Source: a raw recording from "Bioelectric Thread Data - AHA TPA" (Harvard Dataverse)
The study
The authors make fibrin threads seeded with human iPSC-derived cardiomyocytes (WTC-GCaMP6f line), meant to carry excitation between pieces of heart tissue. The collection tests them between engineered tissues, alone under pacing, and sutured into a perfused rat heart.

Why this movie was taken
It is one of repeated, non-independent trials, paced and unpaced, on one preparation at day 2 of coupling. Two linear engineered heart tissues (upright bars) are bridged by a thread (crossbar). The left tissue is stimulated: 16 pulses, the first at 0.29 s, then every 0.500 s (2 Hz, from the trigger channel); a stimulus does not imply a response. Left panel: raw fluorescence, grey, voltage dye di-4-ANEPPS. Right panel: -dF/F, 0-5%, black-purple-orange-pale yellow; the dye dims on depolarisation, so bright means depolarised. 409 frames of 20 ms, each averaged from 1 ms frames, 0-8.18 s, the whole recording. Scale unknown. The change is measured against a 2 s running baseline, lightly smoothed and damped in dim areas. Motion is not corrected: edge flicker may be movement, and glow beside tissue may be scattered light. Use of a contraction blocker is not recorded.

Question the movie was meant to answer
When the left tissue is paced at 2 Hz, where and when does the voltage signal change in the two tissues and the thread, and how does this relate to the pulses?

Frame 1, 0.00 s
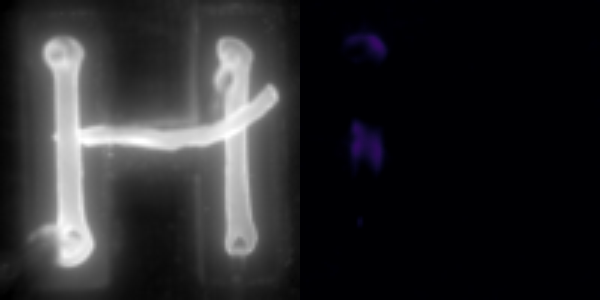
Two engineered heart tissues, each a strip of human iPSC-derived cardiomyocytes, lie parallel, bridged by a fibrin thread seeded with the same kind of cell. The thread meets the left tissue near mid-length, then crosses the right one and ends freely beyond it. In cardiac muscle generally, a stimulus opens sodium channels, cells depolarise, and current through gap junctions brings their neighbours to threshold, so an action potential spreads and calcium entry triggers contraction. For the thread to act as a cable, its own cells must be excitable and must have coupled electrically to both tissues within two days; physical contact alone would not suffice. Pacing the left tissue tests this: conduction would appear as depolarisation in left tissue, thread and right tissue, in that order and locked to the pulses.

No pulse has yet been delivered. The thread and right tissue show no detectable depolarisation, consistent with rest. The left tissue gives a weak di-4-ANEPPS signal at its upper end and around the thread junction, with a speck near its lower end. This could be the tail of a spontaneous beat, since iPSC cardiomyocytes often fire unprompted, but patches hugging the edges could equally be movement or a baseline poorly set at the recording's start. One frame cannot decide.

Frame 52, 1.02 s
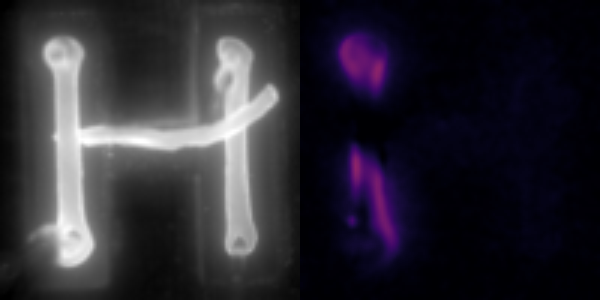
The left tissue is firing on its own rather than following the stimulator: bands of depolarised muscle separated by resting muscle were already travelling before the first pulse. Each band moves upward continuously from one moment to the next, so the waves run from the lower to the upper end. A new wave shows first on the outer edge just above the lower end hole, then within about 0.1 s at the tip; activity from the tip climbs the inner side and joins the outer limb above the hole.

Successive waves pass the lower mid-tissue at 0.32 and 0.94 s, a cycle of about 0.62 s against 0.50 s for pacing, which argues against 1:1 capture so far. Two active zones at once mean each wave is shorter than the tissue: cells stay depolarised for only about 0.24 s while the front takes nearly 0.7 s from there to the upper end. A rapid focus or a small re-entrant circuit near the lower end could feed such waves. This order favours electrical activity over the earlier baseline explanation, though movement may sharpen the edges.

The thread and right tissue show only a faint, diffuse haze, so no transmission is evident.

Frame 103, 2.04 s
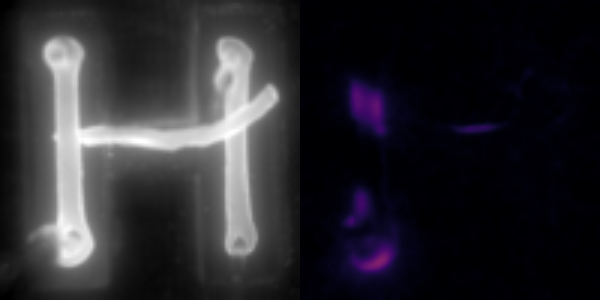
The left tissue keeps its own rhythm instead of following the stimulator. Waves reach the upper end at 0.98 and 1.59 s, still about 0.62 s apart, and patterns 0.50 s apart differ, which strengthens the case against 1:1 capture at 2 Hz. Each wave starts near the lower end and takes about 1 s to climb the whole tissue, and its continuous advance leaves no room for a faster rhythm running downward. Whether a focus or a small re-entrant circuit feeds it remains a guess.

The thread now gives a signal: a thin streak along one edge near the right tissue, faint at 1.70 s and stronger by 1.88 s, still there at 2.04 s. It neither travels from the left junction nor tracks the left tissue's bands, and the thread there has not moved; its raw fluorescence fades at the same slow rate as the rest of the thread. The streak and the faint outlines around the right tissue's upper part are therefore probably baseline effects rather than depolarisation. Waves have passed the thread junction near 1.2 and 1.8 s without yet firing the thread, and the right tissue shows no clear activation.

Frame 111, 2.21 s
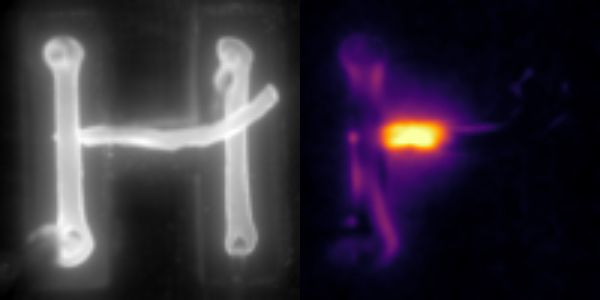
The thread has now fired: a wave of depolarisation starts at its left junction and runs toward the right tissue. The junction shows a small spot by 2.07 s and is strongly depolarised at 2.11 s. By 2.21 s the front has covered roughly two-fifths of the bridge while cells behind it stay depolarised, as expected from a long cardiac action potential. This orderly advance, with no visible thread displacement, argues against motion. A spot at thread level on the left tissue's far edge is probably the thread's other end firing.

Ignition falls about 0.3 s after the 1.79 s pulse and before the next, as the tail of a left-tissue band leaves the junction. Delayed entry of that wave into the thread is plausible; a spontaneous focus there is not excluded. The left tissue's bands shift upward in small steps, supporting upward conduction. The older streak scarcely changes, and the right tissue has not clearly activated.

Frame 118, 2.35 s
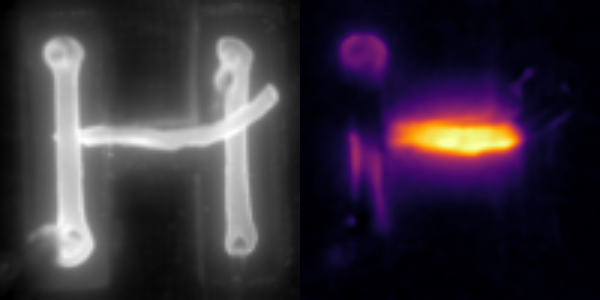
The thread conducts its action potential across the whole bridge: the depolarised front reaches the near edge of the right tissue by 2.35 s, about 0.28 s after ignition. It advances at nearly constant speed all the way, changing by less than about a tenth, so the resting muscle ahead puts no obvious brake on it along the bridge, and the seeded cells appear continuously coupled. Cells at the left junction, first to fire, have begun repolarising, so recovery follows activation in the same direction.

The right tissue is still silent, so arrival is not yet transmission. The earlier streak has been overtaken by the front.

In the left tissue, one band has moved into the upper end while the next has left the lower end and reaches thread level. The 2.29 s pulse adds no visible new activation. The far-edge spot, which rose abruptly just after the thread ignited, stays depolarised until about 2.3 s and then fades with the junction cells; that time course matches the thread rather than the left tissue's bands, so it is probably the thread's other end, though the next band now reaches it.

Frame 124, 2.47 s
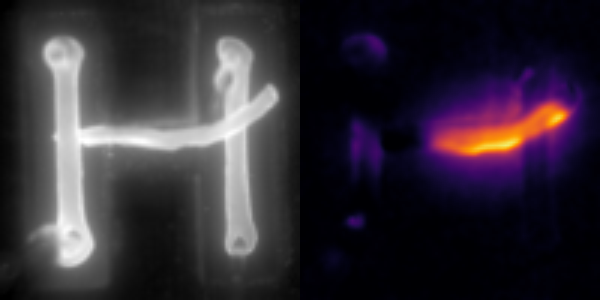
The thread's action potential has run on past the right tissue and nearly reached its free end, with the muscle beneath not yet clearly excited. Depolarisation enters the crossing at about 2.35 s and then follows the thread's oblique path, leaving the right tissue above and below with only haze and faint edge lines. Only about 0.1 s has passed since it arrived, so slow charging of the muscle and outright failure cannot yet be told apart; local activation under the thread would be hidden.

The front slows by roughly a quarter over the crossing and regains its pace beyond it, as expected if thread cells lose current there to resting muscle, though the thread's curve could also contribute. Repolarisation follows in the same direction and has cleared about the first third of the bridge. Junction cells were depolarised for roughly 0.25 s, a plausible cardiac action potential duration.

In the left tissue, the upper-end and thread-level bands fade while a small spot grows near the lower end, beginning the next wave, still without an evident response to the 2.29 s pulse.

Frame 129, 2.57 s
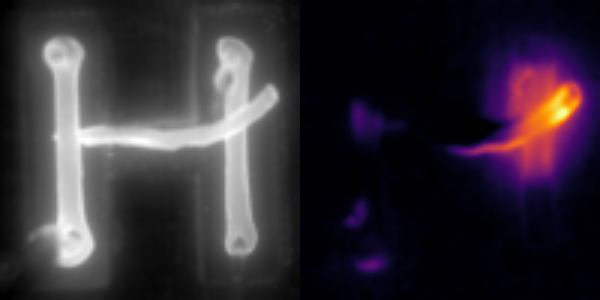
The right tissue has now fired, so the thread has transmitted excitation to it. From about 2.45-2.5 s, depolarisation spreads both up and down the muscle from the crossing, spanning its full width by 2.57 s with fairly distinct leading edges; scattered thread light would not advance like this while most of the bridge repolarises.

The muscle fronts leave the crossing roughly 0.1 s after the thread's front entered it. The thread's own front needs about that long to traverse the crossing, so the extra delay at the contact is small, probably a few hundredths of a second. That suggests a workable contact, with thread cells supplying enough current to charge the larger muscle. A coincident spontaneous beat is not excluded by one event, though the origin at the crossing argues against it.

The thread's free end is fully depolarised by about 2.53 s, while repolarisation nears the right tissue, leaving a late strip along one edge that could include movement.

In the left tissue, the upper band fades, the thread-level band shifts upward and new activity appears at the lower end, continuing its own rhythm with no pulse in this interval.

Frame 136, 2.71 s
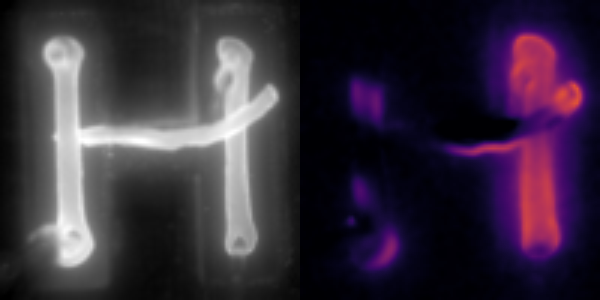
The right tissue has now conducted the transmitted action potential to both its ends. The upward front fills the upper end by about 2.65 s; the downward front, at a nearly steady pace, reaches the lower tip by about 2.70 s. The downward wave travels about as fast as the thread's own wave and the upward one somewhat more slowly, so once cells beside the crossing fire, each excites the next without a visible pause. Cells beside the crossing are still depolarised.

The thread repolarises over the crossing, leaving its free end last, so recovery retraces activation. The strip on the bridge barely changes, and the opposite side reads dark; the thread's raw outline has shifted very slightly sideways, so these paired opposite signals come from contraction rather than prolonged depolarisation.

In the left tissue, the bands keep moving upward without a pulse. The lowest activity curves from the tip along the inner side of the end hole, while a separate patch, first seen slightly earlier, climbs the outer edge. Two limbs spreading from the same end do not show a wave circling the hole, though a small hidden circuit is not excluded.

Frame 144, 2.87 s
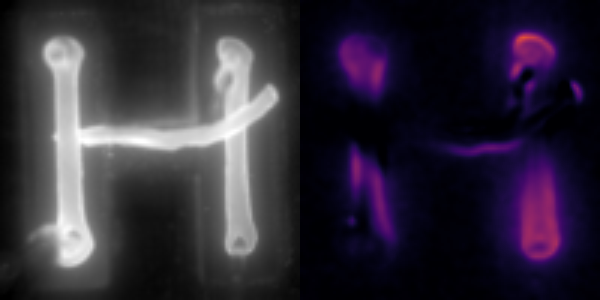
The right tissue is recovering in the order it fired: muscle beside the crossing repolarises first, and by 2.87 s depolarisation remains mainly toward both ends. Cells near the crossing activated at about 2.49 s and stayed depolarised for about 0.32 s, slightly longer than the thread's cells.

The thread's free end has mostly repolarised. Its leftover crescent sits beside dark areas, and similar bright-dark pairs appear around the right tissue's upper side hole, so contraction probably shifts these edges. The bridge strip fades too, fitting slow mechanical relaxation.

In the left tissue, the upper band enters the upper end. The lower activity leaves the end hole and lengthens up the inner side, while a second limb lies along the outer edge; both climb the tissue, and no activity is seen returning across the top of the hole to close a circuit. This movement was underway before the 2.79 s pulse. The upper end brightens after it, but continuously with the band, so capture is not evident. The thread has not refired.

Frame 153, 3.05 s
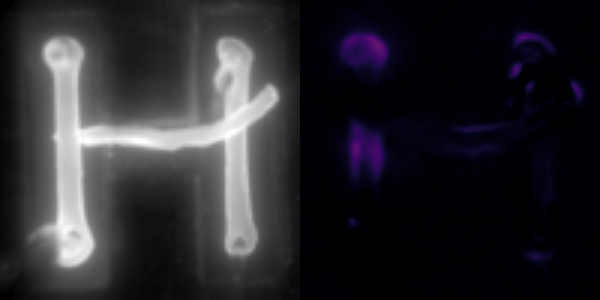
The right tissue completes its recovery. Repolarisation sweeps from the crossing down to the lower tip, which darkens mostly between 2.93 and 3.01 s. The tip activated at about 2.69 s, so its action potential lasted about 0.27 s, and the last muscle to fire is the last to recover. The thin rims left at both ends are more likely displaced edges than depolarised cells. On the bridge, the strip along one edge fades as a fainter one emerges along the opposite edge, supporting mechanical relaxation.

In the left tissue, activity in the upper end dies away while the two limbs below draw up from their lower ends, becoming nearly level beside the thread junction. A band last arrived at this level about 0.62 s earlier, so the rhythm persists; no pulse fell here.

The thread stays silent. The left-tissue wave that reached its junction near 2.4 s found its cells still depolarised or barely recovered, so that wave could hardly have entered; the wave now arriving is a fairer test. If left-tissue waves do drive the thread, entry is intermittent, since earlier waves also passed without firing it.

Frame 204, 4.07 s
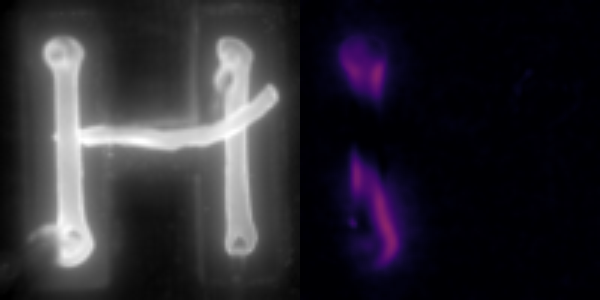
The left tissue completes about one and a half more cycles of its own rhythm, not captured by the pulses at 3.29 and 3.79 s, which met the wave in different phases. Its waves pass the lower mid-tissue at 3.41 and 4.04 s, again a little over 0.6 s apart. Around the lower end hole, activity again appears on the outer edge, then the tip, then the inner side. The outer and inner limbs both climb and merge above the hole; nothing returns from the inner side to restart the outer edge, so this sequence looks like spread from a source near the outer edge rather than a circuit around the hole. A smaller circuit hidden there remains possible.

The thread and right tissue stay silent while waves pass the thread junction near 3.1 and 3.7 s. The thread had repolarised long before, making refractoriness of the thread itself unlikely; weak coupling, or an independent beat in the thread at 2.07 s, fits better.

The bridge strip fades by 3.73 s. Having begun before the thread fired, it was probably contraction shifting the 2 s baseline.

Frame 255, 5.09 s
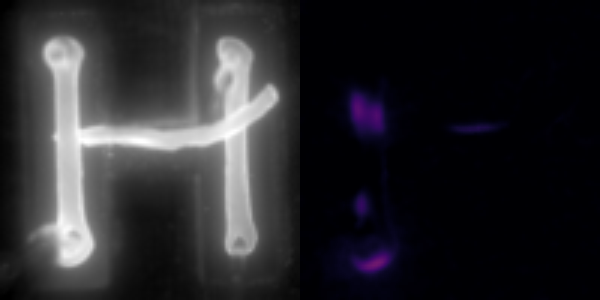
The left tissue completes another one and a half cycles of its own rhythm, still ignoring the stimulator. Patterns at matching delays after the 4.29 and 4.79 s pulses (4.41 and 4.93 s) differ, while waves cross the lower mid-tissue at 4.04 and 4.68 s, close to the usual 0.62 s apart. Beside the lower end hole, activity appears on the outer edge by 4.41 s; by 4.57 s one patch lies above it and an arc rounds the tip, and by 4.75 s they form two limbs. This divergence again fits a rapid focus, or a small hidden circuit, near the outer edge.

A tiny spot at this edge persists through the cycle instead of following it and then vanishes abruptly at about 4.8 s, so it is probably a local optical or mechanical effect rather than firing cells.

A wave passes the thread junction near 4.3 s without firing the thread or right tissue; the next reaches it near 4.9 s and is only now leaving. The bridge strip returns by 4.93 s and strengthens. Since it preceded the earlier thread beat, it may again reflect a baseline influenced by an approaching contraction, but no thread activation is visible yet.

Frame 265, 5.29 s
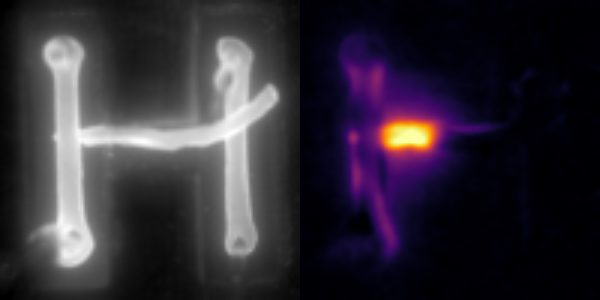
The thread fires again, roughly 3.1 s after its first beat. Cells at its left junction begin depolarising at about 5.15 s and are clearly active by 5.19 s; the front then covers about a third of the bridge by 5.29 s, at a pace like the first time. Ignition precedes the 5.29 s pulse and follows the 4.79 s pulse by nearly 0.4 s, later than the 0.3 s before, so it is not locked to pacing.

It does keep step with the left tissue: both beats began about 0.3 s after a left-tissue wave reached the junction, as the tail of its band was leaving. That suits delayed entry, but four waves failed between. Slow automaticity in thread cells near the contact, nudged by the tissue, could produce the same pattern.

The spot at thread level on the left tissue's far edge returns just after ignition, again behaving as the thread's other end. The bridge strip again preceded the beat, supporting the baseline explanation.

The left tissue's bands keep moving, some brightened by scattered thread light. The right tissue has not activated.

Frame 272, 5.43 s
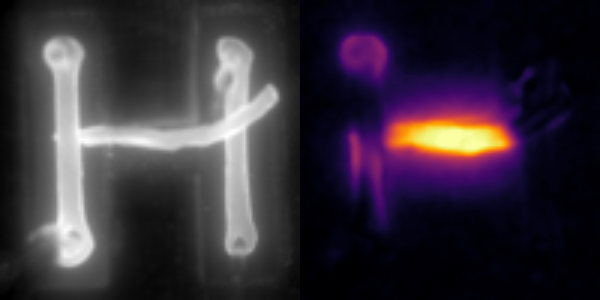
The thread conducts its second action potential across the bridge, reaching the near edge of the right tissue by 5.43 s, about 0.28 s after ignition. That matches the first crossing, so the thread's cells form a reproducible excitable path. The front again keeps a nearly constant pace along the whole bridge, showing no bottleneck in the seeded cells. Cells at the left junction begin to repolarise, again in activation order.

The right tissue is still silent. Faint outlines at its upper part and along the thread's free end strengthen before the front arrives, so they probably show the contracting bridge tugging on them.

In the left tissue, one band enters the upper end while the next draws up to thread level, much as at this stage of the first beat. That recurrence favours entry of a left-tissue wave, though two beats could coincide by chance. The 5.29 s pulse adds no visible activation.

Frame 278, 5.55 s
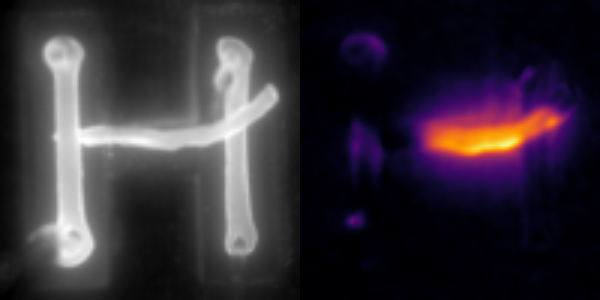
The thread carries its second action potential over the right tissue and close to its own free end, with the muscle beneath still not clearly activated. Depolarisation enters the crossing at about 5.46 s, then follows the thread's oblique path roughly a quarter slower than on the bridge, as in the first beat, nearing the free end about 0.40 s after ignition. Repeated slowing at just this place suggests that the resting muscle draws current from the thread. Faint lines along the right tissue's edges look like scattered light or tugging rather than a spreading front. The muscle's first response also began about 0.1 s after the thread's front entered the crossing, so silence now does not mean failure; a similar interval would be strong evidence for true transmission.

Repolarisation follows from the left junction and clears about the first third of the bridge, again giving action potentials of 0.25-0.3 s. The strong signal along one edge near the crossing probably adds contraction to voltage.

In the left tissue, the upper-end and thread-level bands fade as a spot appears near the lower end by 5.51 s, the same phase relation as in the first beat, which favours coupling between left tissue and thread over coincidence.

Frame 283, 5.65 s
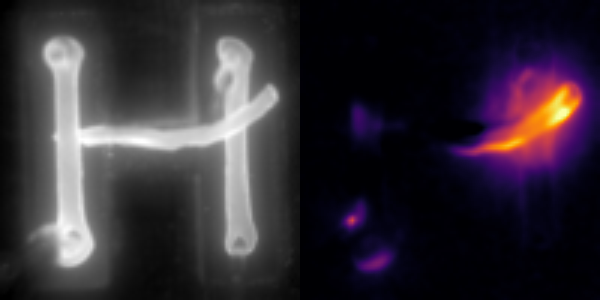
The right tissue is firing again, just above and below the thread crossing, so the thread has probably excited it a second time. Its muscle brightens on both sides from about 5.6 s and across most of its width by 5.65 s, while most of the bridge repolarises, so scattered thread light is a poor explanation. This again comes roughly 0.1 s after the front entered the crossing, matching the first beat to within a frame. The repeat makes a coincidental spontaneous beat much less likely and suggests a dependable contact, although two events are few.

The thread's free end is fully depolarised by about 5.63 s. On the recovering bridge, one edge keeps a narrowing strip while the opposite edge turns dark, as expected from contraction shifting the thread.

In the left tissue, the upper band disappears and the thread-level band fades. A crescent appears at the lower tip from 5.57 s, separate from the outer-edge spot, and extends toward the inner side. No pulse fell here, so this is again its own rhythm.

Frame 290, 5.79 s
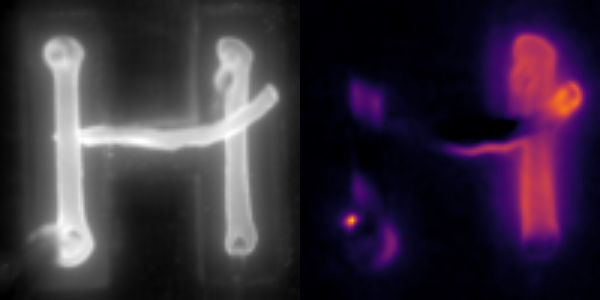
The right tissue conducts its second transmitted action potential toward both ends, which settles the tentative reading at 5.65 s. Full-width fronts leave the crossing in opposite directions: the upper end fills by about 5.75 s, and the downward front, at a nearly constant pace, reaches the lower tip region by 5.79 s. Both match the first beat's timing within a frame or two, so the muscle conducts reliably once excited. The 5.79 s pulse comes too late to have caused this spread.

The thread repolarises over the crossing while muscle on both sides stays depolarised, so these are separate action potentials rather than scattered thread light. The free end again recovers last, and the bridge's bright strip beside a dark edge still suggests contraction.

In the left tissue, the thread-level band brightens again slightly higher up, while the lower crescent moves from the tip to the inner side of the end hole. The outer-edge spot strengthens without moving or following the wave, which suits a local optical or mechanical change better than a circulating front.

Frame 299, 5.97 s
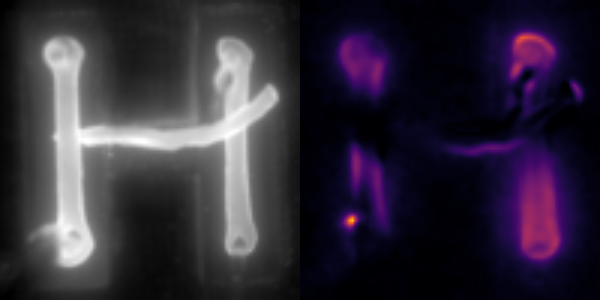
The right tissue repolarises in the order it fired. Downward spread is complete by about 5.82 s, when the lower tip has activated, while muscle beside the crossing, active since about 5.60 s, is already recovering. By 5.97 s that muscle is nearly dark and depolarisation lingers toward both ends, so its action potential again lasted about 0.32 s. Two beats with the same activation and recovery sequence show that the muscle conducts reliably once triggered.

The thread's free end recovers by about 5.93 s; its leftover crescent, like the bright-dark pairs around the right tissue's upper side hole, is probably contraction displacing edges. The bridge strip fades as the thread relaxes.

In the left tissue, the upper band enters the upper end from about 5.91 s, continuous with its earlier movement, so the 5.79 s pulse shows no evident capture. The lower activity becomes two limbs drawing upward. The outer-edge spot stays bright throughout, again favouring a local optical or mechanical effect over a focus, since a focus must repolarise before firing again.

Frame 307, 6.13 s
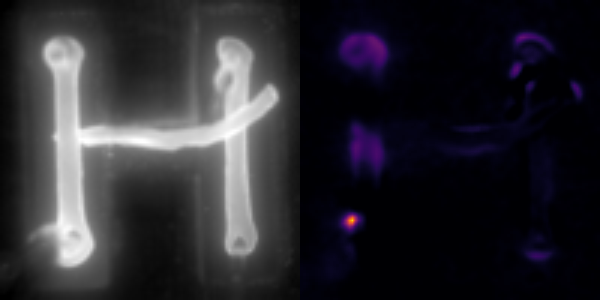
The right tissue completes its second recovery as repolarisation sweeps from near the crossing down to the lower tip, which darkens mostly between 6.05 and 6.11 s. Recovery covers this stretch faster than activation did (roughly 0.15 against 0.2 s), so tip cells had slightly shorter action potentials, about 0.27 against 0.32 s. In some heart preparations, electrotonic current linked to the activation sequence adjusts repolarisation in this way (PMC3792354); that probably applies here. The thin rims at both ends, and the fading strip on the bridge with a fainter one opposite, again suggest relaxation.

In the left tissue, upper-end activity fades while the two limbs draw up to thread level, as at 3.05 s. The thread beats were 3.10 s apart, close to five left-tissue cycles of 0.62 s. That would mean roughly one wave in five enters the thread, though two beats cannot establish a ratio. The thread has not refired, and no pulse fell here. The outer-edge spot barely changes, again setting it apart from the travelling waves.

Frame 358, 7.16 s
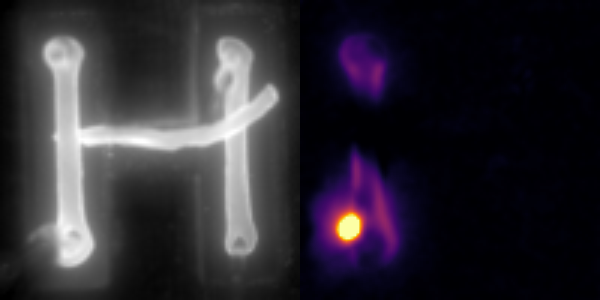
The left tissue keeps its own rhythm through the 6.29 and 6.79 s pulses: patterns 0.19 s after each (6.48 and 6.98 s) differ, whereas waves cross the lower mid-tissue at 6.49 and 7.11 s, 0.62 s apart. The crescent at the lower tip again becomes two limbs that draw upward to thread level.

Beside its lower end hole, the outer-edge spot vanishes by about 6.42 s, then returns far stronger within a few hundredths of a second near 6.77 s and stays beyond the 5% range to 7.16 s. Cells there cannot simply be firing with the rhythm: raw fluorescence drops in one step and does not recover while waves pass, and the glow spreads beyond the muscle. A local optical change, perhaps a gas bubble or a shift at the thin structure touching the tissue here, probably the stimulating electrode, is more likely, and could hide any focus or circuit.

The thread and right tissue stay silent though waves pass the junction near 6.2 and 6.8 s. Their leftover rims and the bridge strip fade as they relax. The one-in-five idea predicts no thread beat yet.

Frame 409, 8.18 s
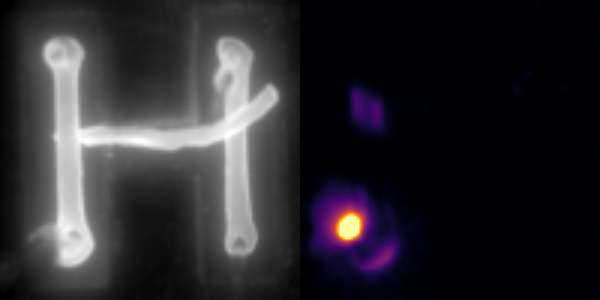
The left tissue ends the recording still on its own rhythm. Its patterns 50 ms after the last two pulses (7.34 and 7.84 s) differ, while the last waves cross the lower mid-tissue at 7.11 and 7.72 s, again about 0.62 s apart. The wave continues past the final pulse at 7.79 s, so I see no capture in the whole run. The stimulus is not entirely without effect, though: firing at the lower tip came at intervals of 0.56-0.68 s that depended on where each beat fell between pulses, while the tissue above stayed far more regular. Pulses probably hasten or delay cells at that end without taking over the tissue.

The thread and right tissue stay silent as waves pass the junction near 7.4 and 8.0 s. A third thread beat, if spaced like the first two, would be due at about 8.25 s, just after the recording stops, so one-in-five entry remains untested.

The spot beside the lower end hole stays saturated throughout, reinforcing a local optical cause.

Overall, the thread twice conducted from its left junction and very probably excited the right tissue both times. Its beats kept a fixed delay to left-tissue waves rather than to pulses, which favours entry from the left tissue, but its own cells are not excluded.

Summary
Cardiomyocytes in two engineered tissues and a seeded fibrin thread pass excitation to coupled neighbours. Throughout the recording, the left tissue fires its own waves, which travel upward from near its lower end every 0.62 s. Short action potentials (about 0.24 s) and slow conduction, roughly a third of the thread's speed, leave two bands present at once (4.07 s).

The thread fires only twice. At about 2.07 and 5.15 s, depolarisation begins at its left junction, crosses the bridge at nearly constant speed in about 0.28 s and continues toward the free end (2.47 s). The right tissue fires from its crossing at about 2.49 and 5.60 s, roughly 0.1 s after the front enters the crossing. Its waves spread both ways, reaching the lower tip by about 2.70 and 5.81 s. Thread and right tissue repolarise largely in activation order, after action potentials of roughly 0.25-0.33 s, then stay silent. Contraction shifts some edges. From about 6.77 s, a saturated, stationary spot beside the left tissue's lower hole is more likely an optical disturbance at the electrode than cell activity.

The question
The pulses do not capture the left tissue at 2 Hz: its 0.62 s rhythm began before the first pulse and runs through all sixteen. Only the lower tip responds, firing at 0.56-0.68 s intervals that depend on pulse phase; a second 2 Hz trial of this preparation shows the same dependence. The thread activates from left to right at 2.07-2.49 and 5.15-5.60 s, and the right tissue follows from its crossing (2.49-2.70 and 5.60-5.81 s). Ignition comes about 0.28 and 0.36 s after the preceding pulses but about 0.3 s after a left-tissue wave reaches the junction in both beats, so it keeps step with the tissue, not the stimulator. Thread conduction is clear and thread-to-right transmission strongly supported. Left-to-thread transmission is likely but not proven, because four waves out of five are not followed by a beat.

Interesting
First, the left contact seems to fail at high rate. The thread fires 3.10 s apart, five left-tissue cycles; in the second 2 Hz trial it fires about every six cycles. In two unpaced trials, where the left tissue beats only every 1.2-3 s, every beat starting there entered the thread within about 0.15 s. Rate-dependent block at a weak contact explains this well; automaticity in thread cells, entrained by the tissue, is less likely. Slowing the left tissue, or cutting the thread free of it, would decide.

Second, the source of the rapid waves is unknown. Neither unpaced trial shows them, so stimulation or the electrode may have provoked them, but they were already running when this recording began. Activation starts on the outer edge by the electrode and spreads both up and around the lower hole with no net rotation, which argues against a circuit around the hole. A focus or a small hidden circuit remains. Long-lasting circulating waves do arise in rings of human iPSC cardiomyocytes (PMC7031392). Higher-resolution mapping before and after electrode contact could separate them.

Third, the thread's wave slows by about a quarter where it crosses the right tissue, in both beats, then recovers, and the muscle responds with little extra delay. Loading by resting muscle is a reasonable cause, though the thread's curve could contribute. Partial gap-junction block should lessen the slowing while lengthening the delay.

